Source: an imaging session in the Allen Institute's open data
# A tug of war between neurons that move together

For eighteen minutes, 53 neurons in the motor cortex of one mouse were split into two opposing teams. Activity in 27 of them pushed a water spout towards the mouth. Activity in the other 26 cancelled the push. The spout arrived on 111 of 117 trials, which looks like mastery.

Yet the circuit never sorted itself into the two teams. Both brightened together as the spout approached, and both fell quiet within half a second of the water. The spout would usually have crept in without any bursts of firing. A few strongly bursting cells sped it up, although the strongest of these usually fired after the reward had been won. At times the whole patch slipped into slow waves and the spout slowed to a crawl. The session shows what upper motor cortex does by its own habits when an arbitrary rule is laid over it and the rule is easy to satisfy.

## The circuit and the rule

The cells lay about 125 micrometres deep in primary motor cortex, near the top of layer 2/3, in a seven-month-old male mouse. Excitatory neurons in this layer connect to one another and feed the layer 5 cells that send commands out of the cortex. Here they carried GCaMP6s, a protein that brightens when firing lets calcium in, and they were imaged about 19 times a second.

Each cell's measured light has two sources. One is the cell body. The other is the neuropil, the mesh of axons and dendrites around it. Below, the "shared signal" is the brightness of the median cell at each moment, and it is probably mostly neuropil. A cell's "own signal" is what remains without that shared part. A "burst" is a jump in the own signal of at least half the resting brightness within about 0.3 s. The typical cell burst about twice a minute. Single spikes would mostly go unseen.

Each trial began with the spout withdrawing and a tone. The mouse then had ten seconds to bring the spout about 6 mm closer, in nine steps, after which a lick released water. The spout moved whenever a "control signal" taken from the cells exceeded a threshold. After a reward, the next trial could not begin until that signal had dropped below it. Twelve warm-up trials came first, in which the spout was driven at random.

In the usual form of this task a single neuron drives the spout, and mice raise its activity within tens of trials while most other cells change little (Daie and colleagues, 2026, a preprint). This session used a different rule, which can be recovered from the commands sent to the spout. The cells were assigned alternately, down the experimenter's list, to a "push" team and a "pull" team. The control signal was the summed brightness of the first minus that of the second, and spout speed followed it. This subtraction predicts the time taken on each trial with a rank correlation of 0.97 and a typical error of 0.13 s. The mouse's earlier training is not known.

## 1. The circuit's largest signal cancels itself

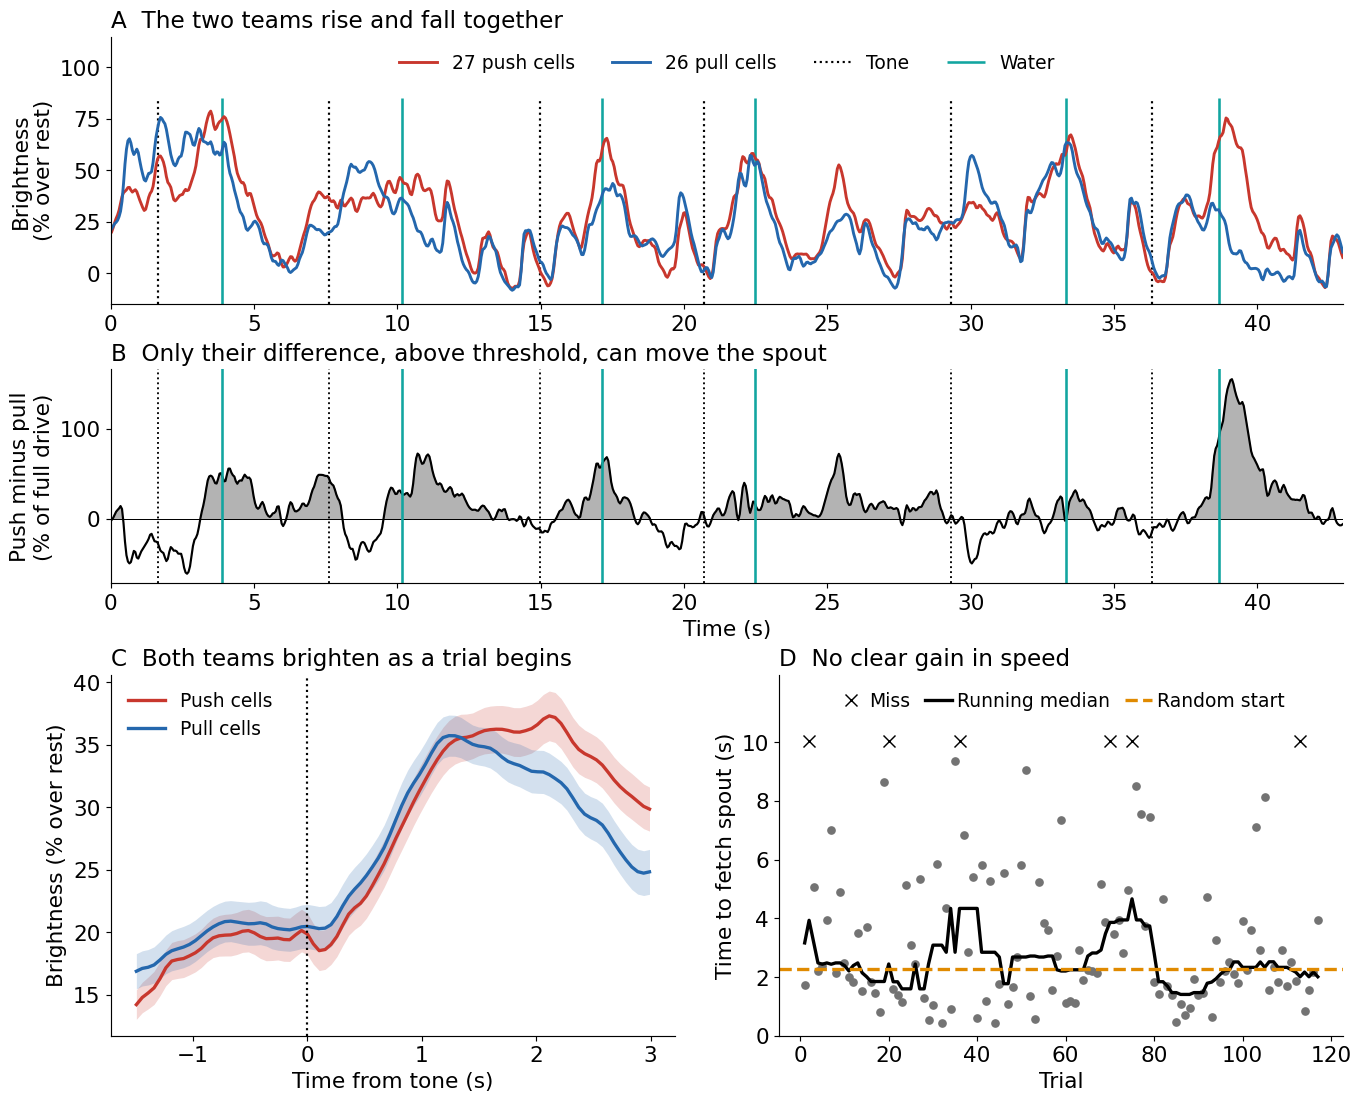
The two teams rose and fell together (panel A), with a correlation of 0.75. Early or late in the session, two teammates were no more alike than two opponents: both kinds of pair correlated at 0.19 on average. The subtraction therefore discarded the dominant pattern in the field. The control signal (panel B) correlated at only 0.07 with the shared signal.

That discarded pattern rose as each trial began. The shared signal climbed from 11% to 22% above rest, reaching halfway at 0.7 s after the tone, and both teams followed (panel C). In the last second before the spout arrived, 42 of the 53 cells were reliably brighter than their session average, 21 from each team. The pull cells cancelled about 90% of the push cells' rise above that average. Much of this was probably neuropil, since only nine cells, six push and three pull, rose reliably in their own signal. Cell bodies did take part, however, bursting about twice as often as before the tone.

The tone alone did little. On 20 trials in which the spout stayed still for about a second after it, the shared signal rose by an unreliable 2 percentage points. When the spout took four or more steps, it rose by 9. But the steps were not enough either. The 78 random steps of the warm-up raised it by only about 1 point, and during the task the field brightened before isolated steps rather than after them. The shared signal also rose, from 8% to 14%, just before the tongue touched the spout in bouts of licking that the mouse began by itself.

A plausible source is input that reaches the whole neighbourhood when the animal gets ready to act. Such input would take no account of the team assignments. Touch, arousal and body movement cannot be separated here, because the mouse was not filmed.

## 2. Ordinary fluctuations were enough to fetch the water

The circuit succeeded from the start, on nine of the first ten trials. The median time to fetch the spout was 2.5 s in the first third of the session, 2.9 s in the middle and 1.9 s in the last. The scatter was wide, and there was no reliable trend (panel D above).

The threshold was low enough that the control signal exceeded it 58% of the time. Recorded activity, replayed through the rule from random starting moments, would have fetched the spout on 97% of attempts in a median of 2.3 s. The real trials gave 95% and 2.4 s. Teams drawn at random from the same cells, with an equally lenient threshold, would have succeeded 99% of the time in 2.2 s. The true teams had no advantage over teams that were never connected to anything.

Success did not even require bursts. At rest the difference between the teams lay so close to the threshold that random flicker in the measured light kept crossing it. That noise alone would have fetched the spout on more than 90% of attempts, in five to seven seconds. When no cell was bursting, the real spout still crept forward at about 0.9 mm per second.

One result hints at a change. A minute of warm-up activity, replayed through the same rule, would have succeeded 80% of the time and taken 5.8 s, no better than noise. Only about 5% of equally long stretches of the task were that slow. But that warm-up minute was almost waterless, so engagement and responses to water could explain the gap as well as learning could.

What the cells added was speed, and they added it unevenly. Over the whole session four push cells supplied 54% of the variation in the control signal, and one supplied 23%. Much of that came between trials: while the spout was travelling, the shares were 27% and 3%. Even so, replayed without the bursts of these four cells, the median trial took about five seconds. When cells burst rarely and differ greatly in burst size, equal votes give unequal influence. Once the shared signal has cancelled, a large burst in one cell can carry a trial. So easy a rule probably left the circuit little reason to change.

## 3. Water quiets the field

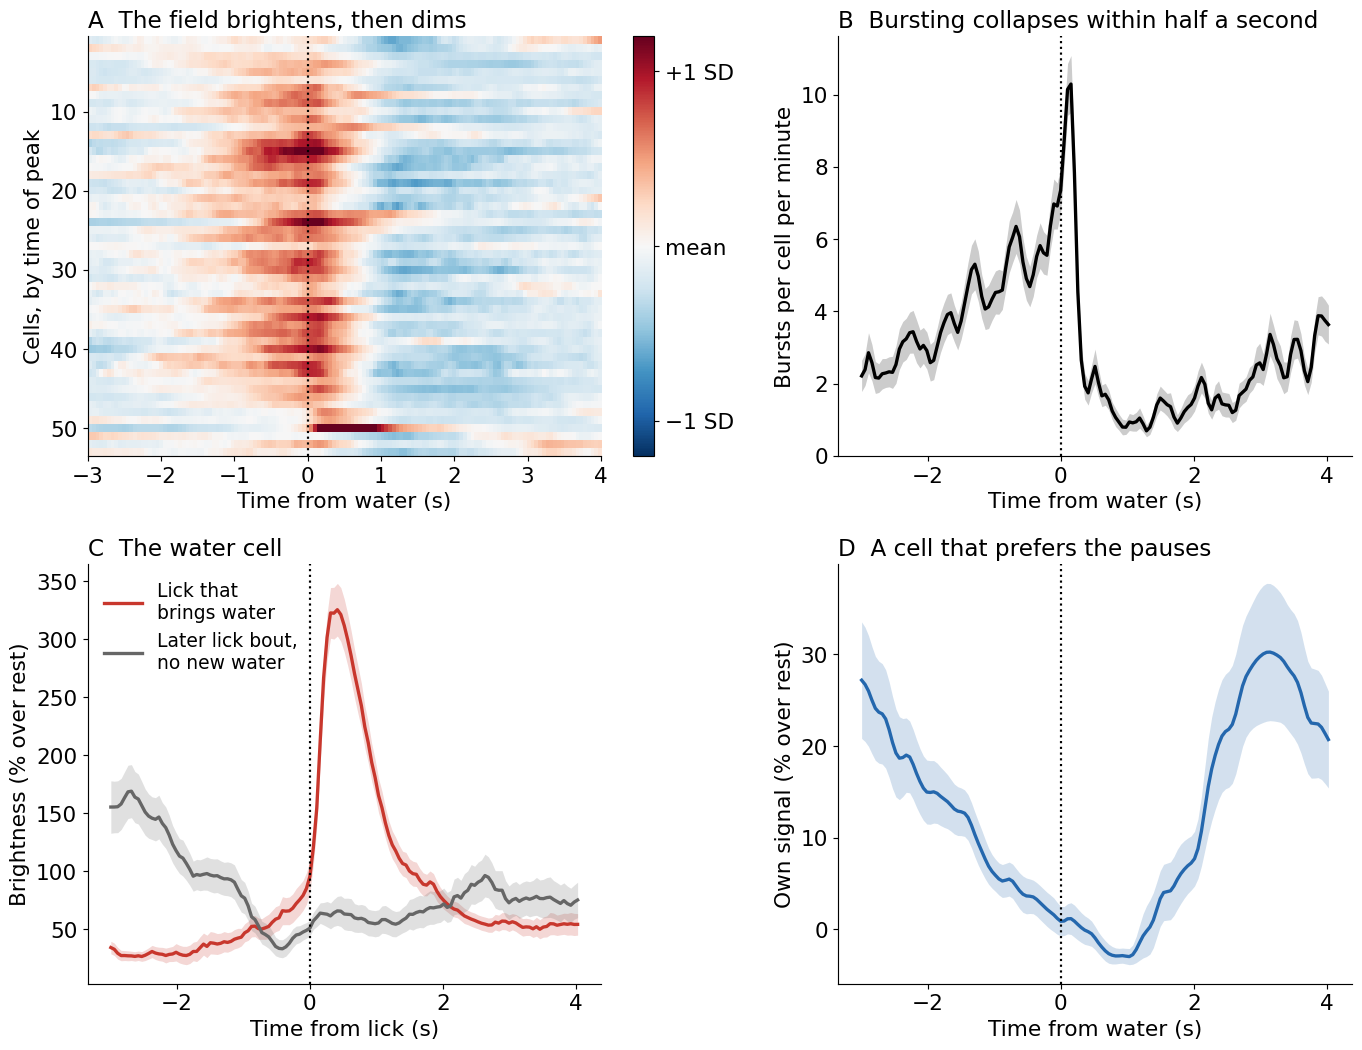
The sharpest transition in the trial came when the mouse got what it wanted. In the second before water, cells burst 5.6 times a minute on average. The rate leapt briefly to about 10 as the water came, largely because of one cell described below. By 0.3 to 0.5 s it had dropped to 1.9, and from then until two seconds it averaged 1.3 (panel B). That is less than half the session average of 3.1. Bursting fell in 49 of the 53 cells. The shared signal dropped from 28% above rest to 5%, and it fell after 108 of the 111 rewards (dimming in panel A).

All this happened while the mouse was licking hard, about eleven times in two seconds. This patch of motor cortex was quiet while the tongue was at its busiest.

The drop was more than the natural decline of a high signal. From equally bright moments earlier in trials, the shared signal slipped only from 27% to 22%. Nor did it follow simply from the spout's arrival. On nine trials the mouse was slow to collect. There the shared signal changed little after arrival and fell, from 17% to about zero, only after the water. Licking alone did not reproduce it either: in later bouts with no new water, cells burst at an ordinary 3.2 times a minute. Most of those bouts were weak, but the same held in eleven that were nearly as vigorous as drinking. Sideways movement of the brain accounted for about 5% of the dimming, and movement in depth was not measured.

The most pronounced exception to the build-up was a pull cell that preferred the pauses (panel D). Its own signal stood 35% above rest before the tone, sank to 5% during the approach, vanished during drinking and returned about three seconds after the water. Seven cells showed such a rebound. The rule exaggerates this pattern, because a burst in a pull cell both holds the spout back and helps to trigger the next trial.

Two mechanisms could quiet the field. The drive associated with waiting and reaching may end once drinking begins, leaving rhythmic licking to circuits elsewhere. Or local inhibition may rise. In other mice, parvalbumin-expressing inhibitory neurons in motor cortex respond to reward (Lee and colleagues, 2022). Inhibitory cells were not labelled here, so both remain possible.

## 4. The loudest cell fires as drinking begins

Five cells raised their own signal just after the reward, and one dwarfed the rest. This "water cell" rose most steeply about 0.15 s after the valve opened and peaked, on average, at more than 300% above rest (panel C above). It gave a large response, a rise greater than its resting brightness, to 66 of 110 full rewards. It did so at only 7 of 70 later, mostly weaker, lick bouts.

On the nine trials with late collection it never answered the spout's arrival, and on four of them it answered the delayed water. It also gave no prompt response on four occasions, three of them in the warm-up, when the valve opened for only a hundredth of a second and presumably gave almost nothing. Yet water alone was not enough. The cell gave no large response to any of the four full rewards that the mouse took more than six seconds to collect. And although it burst hugely at the one full reward of the warm-up, before it had any control over the spout, that burst began about 0.2 s ahead of the water.

This was the push cell that supplied 23% of the control signal's variation. As a result, the command to bring the spout peaked 0.4 s after the water, when the spout had already arrived. The water cell accounted for essentially all of that late rise.

Its burst even had a cost, because the next trial had to wait for the control signal to subside. The median wait was 2.2 s after a large response and 0.9 s otherwise. Waiting of this kind, from all causes, took up 26% of the session.

Layer 2/3 cells in motor cortex are known to respond to reward (Lee and colleagues, 2022). This one could be receiving the feel of water in the mouth, a signal of success, or a copy of the switch from probing to drinking. Because it could fire ahead of the water, and ignored rewards that the mouse had been slow to take, it may be tied to eager drinking more than to water itself. That reading is a guess.

## 5. Two push cells trade places

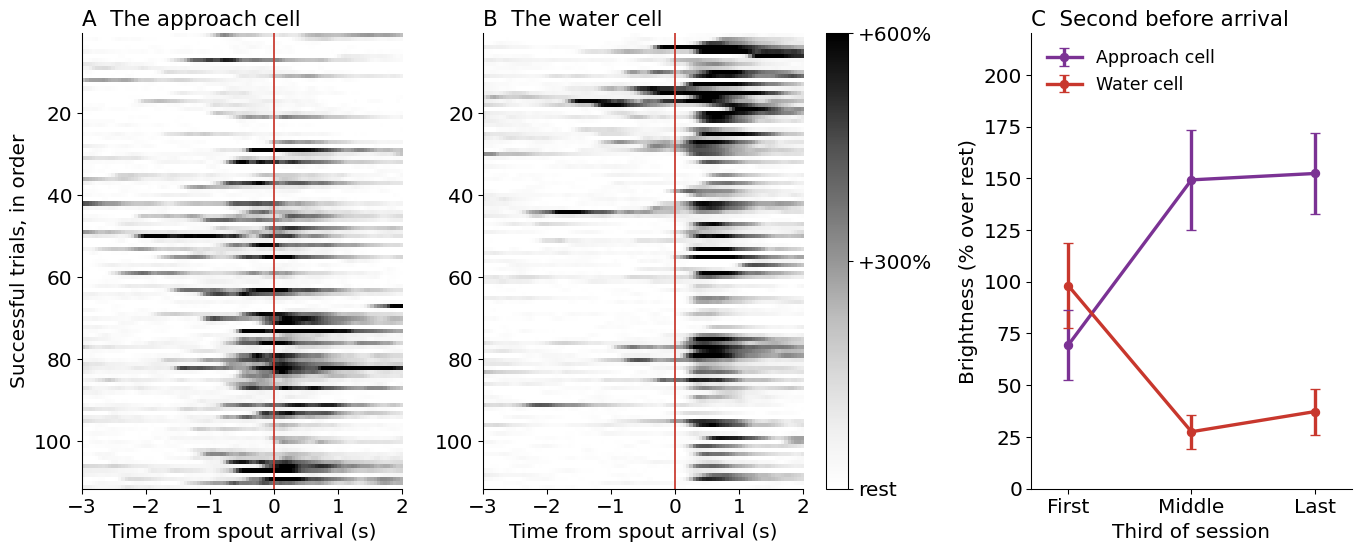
Steady performance concealed a change in which cells did the work. Early on, the water cell often burst before the spout arrived as well as after. That early firing largely disappeared after about twenty trials (panel B). Its brightness in the second before arrival fell from 98% above rest in the first third to 37% in the last. Its answer to water persisted, though it came on 58% of late rewards against 77% of early ones.

Another push cell, the "approach cell", went the opposite way, from 69% to 152% (panels A and C). It was strongly active before 7 of 36 arrivals in the first third and before 21 of 38 in the last. Its share of the push team's own signal before arrival grew from 6% to 23%, while the water cell's shrank from 26% to 5%. In replay, removing the approach cell's bursts would have added 0.3 s or less to the average early trial and about 0.7 s to the average late one.

A change of focus is an unlikely explanation. The approach cell's resting brightness and its largest bursts both grew by only about a tenth, while its activity before arrival roughly doubled.

This could be reinforcement at work, since a push cell that fires just before water is well placed to be strengthened. But the wider population gives that idea no support. Only 25 of the 53 cells changed in the direction that would help their team's role, as expected by chance, and these two were singled out for having changed most. The task itself also changed over the same period, with shorter pauses from trial 15 and larger rewards from trial 37. The approach cell became more active outside the approach too. And it had already burst around the first lick at three of the four warm-up rewards. A plausible guess is that it belongs to a movement the mouse already had, and that the mouse came to make that movement more often.

## 6. Slow waves take over, and the spout slows

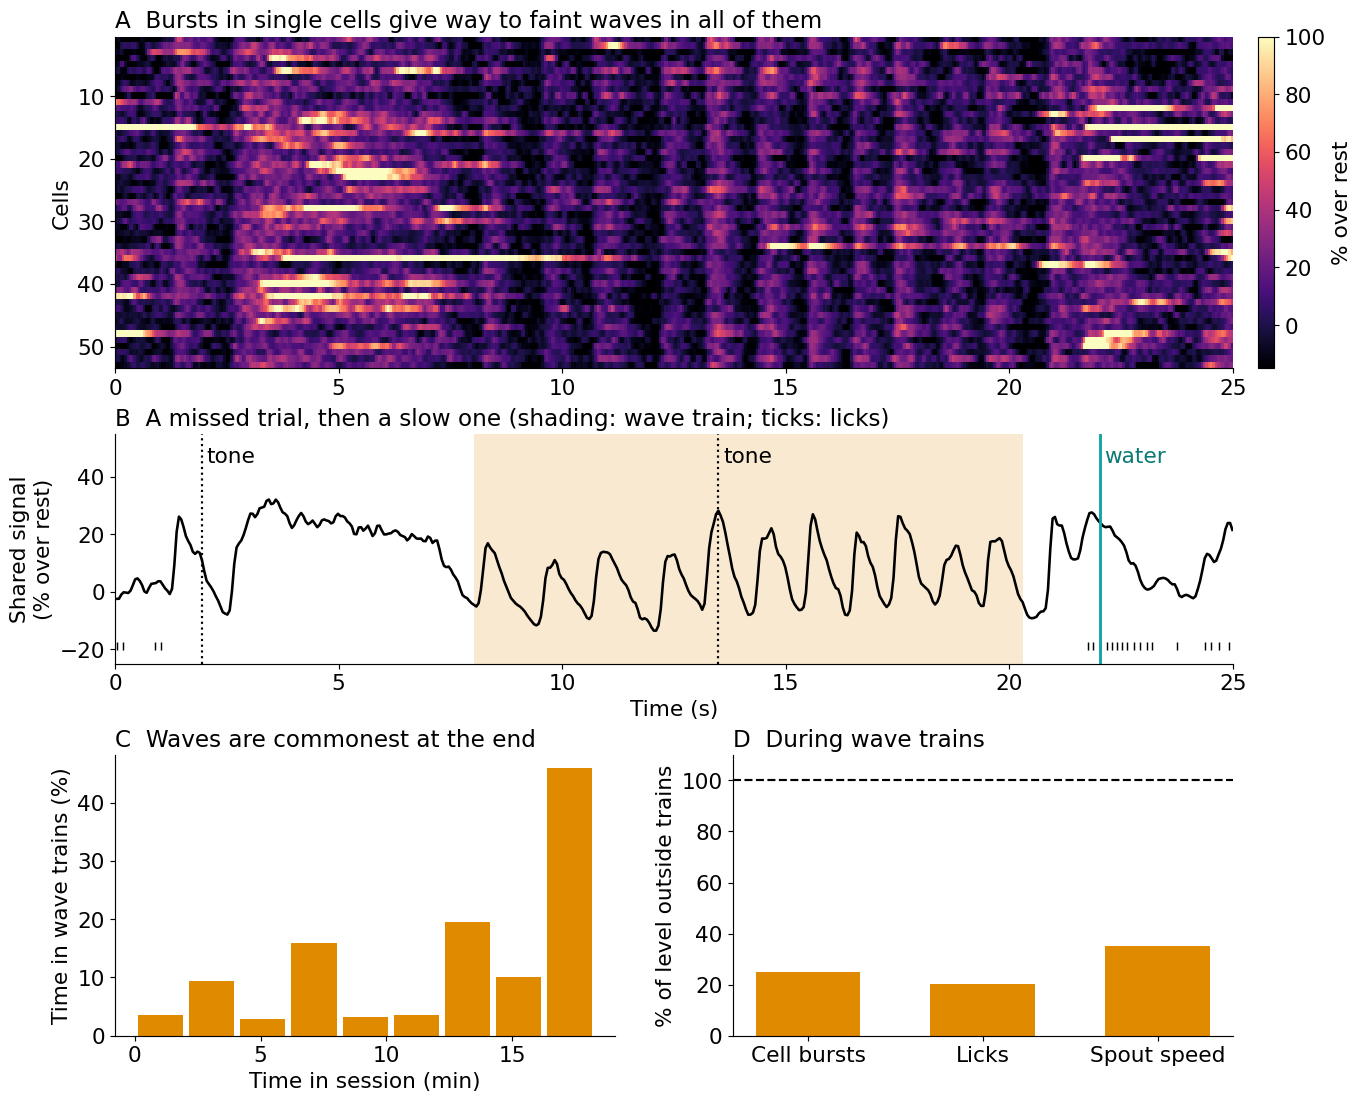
At times the field entered a different state. Bursts in individual cells gave way to trains of small waves seen in every cell at once (panels A and B). Each wave rose by about 24% of resting brightness within a tenth of a second and faded over most of a second. The next followed a median of 1.3 s later. There were 24 trains of at least three waves, and the longest had twelve.

The waves appeared in all 53 cells, and 90% of the cells kept time with one another to within about 35 ms. Cells that burst a lot showed no larger waves than cells that seldom did. Fewer than one cell, on average, gave a large burst per wave. The waves therefore probably reflect synchronous activity in the surrounding axons and dendrites, with few strong responses in cell bodies.

During trains, bursts fell to a quarter of their rate at other times and licking to a fifth. The spout advanced at 0.7 mm per second instead of 2.0 (panel D), close to the pace that noise alone sustains. Even within slow trials, its speed halved. This follows from the rule: a wave that lifts both teams equally cancels, and the lopsided bursts that speed the spout had become scarce. On four trials the mouse left an arrived spout untouched for 6 to 11 s, and trains filled between a third and all of those delays.

Trains occupied 8% of the first fifteen minutes and 37% of the last three (panel C). Satiety may have contributed, but it cannot be the whole cause, as they also filled about a fifth of the poorly rewarded warm-up. The state was easily left behind. The 15 trials preceded by waves were no slower than the others.

Electrical recordings show that motor cortex produces large, slow voltage fluctuations in quiet wakefulness. Movement suppresses them, and silencing the motor thalamus enlarges them (Schiemann and colleagues, 2015). The waves here may be that idling state, appearing when outside drive lapses, although at 0.75 per second within trains they are slower than the 1.5 to 4 per second reported there in layer 5.

Brain movement is an unlikely cause, since every cell brightened together and the image moved less during trains than at other times. A harder rival is abnormal activity. Some related mouse lines, carrying this or a similar sensor, show brief epilepsy-like discharges at an overall rate of 0.1 to 0.5 per second, which may appear mainly in the neuropil (Steinmetz and colleagues, 2017). These waves fit that description too: counting lone ones, they came about 0.2 times a second over the session. Only an electrical recording could settle the matter.

## What the session says about the circuit

In this one mouse, upper motor cortex moved among three conditions: active while the spout approached, quiet while the mouse drank, and rhythmic, whether normally or abnormally, when it seemed to disengage. Each condition swept across both teams. Individual cells added large, rare bursts with their own timing, before arrival, at the water or in the pauses.

A rule based on subtraction is nearly blind to the shared changes in brightness and very sensitive to those bursts. The state of the circuit probably mattered mainly because it set how often bursts occurred. Whether these 53 hand-picked cells could learn to act as two teams remains open, because eighteen minutes with a lenient threshold never required it of them.

